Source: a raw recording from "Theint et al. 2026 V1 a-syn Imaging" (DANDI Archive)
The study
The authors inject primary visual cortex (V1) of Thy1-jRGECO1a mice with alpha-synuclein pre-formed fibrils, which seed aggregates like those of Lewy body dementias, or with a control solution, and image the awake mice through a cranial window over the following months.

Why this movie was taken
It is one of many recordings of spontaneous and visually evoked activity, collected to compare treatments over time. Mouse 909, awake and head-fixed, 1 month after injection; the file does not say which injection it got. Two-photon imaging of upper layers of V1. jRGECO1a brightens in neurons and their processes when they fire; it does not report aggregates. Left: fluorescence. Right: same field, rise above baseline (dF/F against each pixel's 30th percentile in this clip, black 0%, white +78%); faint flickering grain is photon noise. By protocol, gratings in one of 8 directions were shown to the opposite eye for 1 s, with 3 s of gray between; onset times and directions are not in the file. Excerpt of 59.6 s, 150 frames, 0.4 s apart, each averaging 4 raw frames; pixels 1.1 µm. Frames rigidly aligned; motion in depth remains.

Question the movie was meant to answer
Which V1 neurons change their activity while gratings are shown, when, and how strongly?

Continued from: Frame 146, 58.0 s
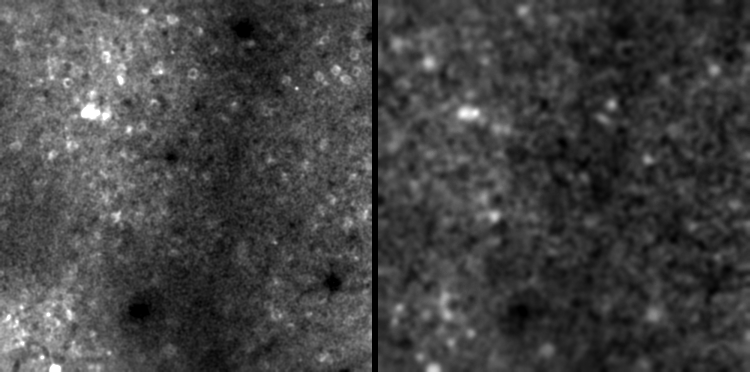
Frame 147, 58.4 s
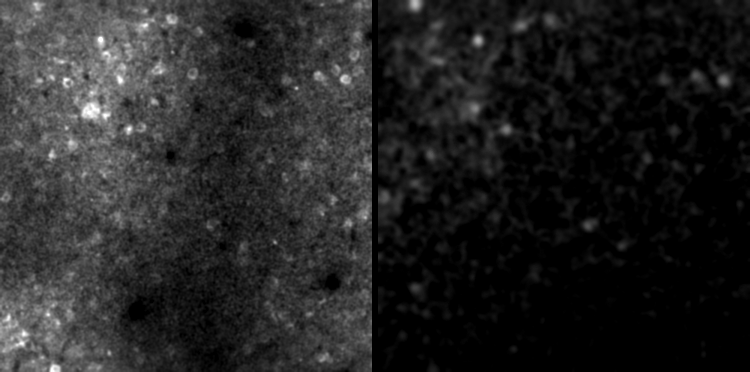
The broad rise of 58.0 s collapses in one 0.4 s step, while a few different neurons brighten against it. Neuropil falls from about 19% to near baseline, and the vessel gaps keep their relative edges, so a brief shared input ending fits better than brain movement in depth. The fall is deepest in the lower part of the field, while the densely labelled region keeps a mild residual signal, so activity there may be outlasting the rest.

The large soma fades to a paler, mottled disc with a weak off-centre residue. That residue lies on the side that joined late, at 58.0 s, while the compact side that fired first has faded further. This order supports two touching neurons, the second still clearing its calcium.

At the far edge, one soma brightens, so spiking is plausible. Two somata in the densely labelled region also become prominent, one at its outer edge. They rise while their surroundings darken, so they probably fired too.

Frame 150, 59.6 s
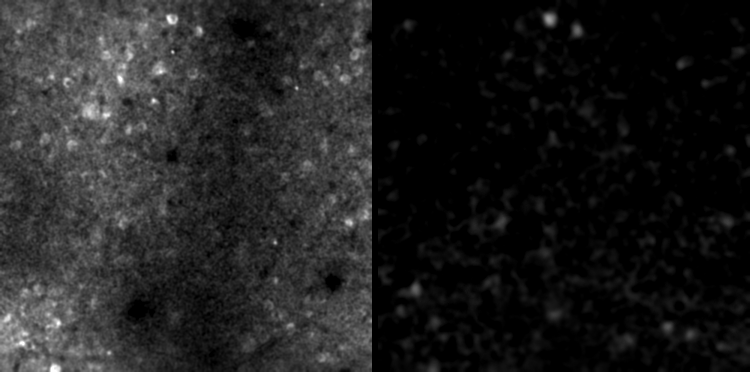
The field drops to near-total darkness and partly rebounds, while three neurons near the outer edges of the densely labelled region give its best evidence of firing. At 58.8 s neuropil is below baseline almost everywhere, yet one soma becomes filled and intense. It then dims stepwise, leaving a trace at 59.6 s, as expected for a burst of spikes followed by calcium clearance.

Two neighbouring somata elsewhere along that edge, already visible, brighten at 59.2 s and stay raised as nearby neuropil falls again, so they kept firing. Both also fired together at 44.0 s. Two others in the region are raised only at 59.2 s, as a single short bout would be.

The far-edge neighbour from 58.4 s is already gone by 58.8 s, which fast clearance allows after a brief burst. By 59.6 s the neuropil is close to baseline everywhere. The firing at 59.2 s falls in the same part of the 4 s cycle as the groups near 16, 32 and 44 s, so it may belong to a grating, but no direction can be assigned.

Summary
Upper-layer V1 pyramidal neurons admit calcium when they spike, and jRGECO1a brightens until it is cleared, halving in roughly 110-180 ms in these mice [PMC6181368]. Here firing was sparse and intermingled: a few neurons rose at a time, mostly for under a second, against a quiet network. The stronger recruitments came at 8.4, 15.2–16.0, 27.2–28.4, 32.0–32.4, 44.0–44.4, 50.0–52.4, 54.8 and 57.2 s. Membership differed, but some partners returned together. One soma fired three separate bouts between 11.2 and 12.8 s. Quiet spells came at 25.6–26.0, 42.4 and 49.2–49.6 s.

Field-wide neuropil rises of 14–25% (3.2, 9.2, 14.0, 18.0, 18.8, 30.0, 40.8 and 58.0 s) ended within one to three 0.4 s steps. Vessel gaps kept the same relative edges and constant puncta kept their brightness, so neither movement in depth nor brighter illumination explains them well. Brief shared calcium entry in dendrites and axons is likelier, and more somata were active when neuropil was high.

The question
The movie answers this partly. Firing follows the 4 s grating cycle: over all 15 cycles, about 1.8 times as many somatic signals fall within one half of the cycle, centred near 0, 4, 8 s and so on, as in the other half. The pattern repeats in both halves of the clip and is absent from a black-screen recording of another mouse. The far-corner soma is the clearest case: at baseline 0.4 s into each cycle, it brightens at 0.8 s in all 15, by about 40% on average, weakly only at 20.8 s. Transients typically exceed their surroundings by 30–100%. Without onset times, which part of the cycle is grating and which direction was shown remain unknown, so tuning and any treatment effect are unanswered.

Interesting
1. The far-corner soma fires on every trial, just after the main recruitment. It may respond to the end of any grating, or be broadly tuned. The timing is certain; the meaning is a guess. Recorded onsets and gratings of varied length would separate these.

2. The field-edge soma, the dim-band soma and one toward the bright cluster fired together near 15.6, 32.4 and 44.4 s, about four and three trials apart. They may share a preferred orientation. Confidence is moderate, because three coincidences are few. Repeated trials with known directions would test it.

3. A few tiny puncta stayed bright whatever the neuropil did. They may be lysosomal jRGECO1a, which accumulates in these lines [PMC6181368, PMC4846379], or lipofuscin. I am fairly sure of the constancy but not the cause. Emission spectra and lysosomal staining would separate them.

4. The neuropil swings, unlike the somatic firing, show no clear 4 s rhythm. Arousal or movement could drive them, but nothing here records either. Recording running and pupil size, with a calcium-insensitive fluorophore as a reference, would test it.

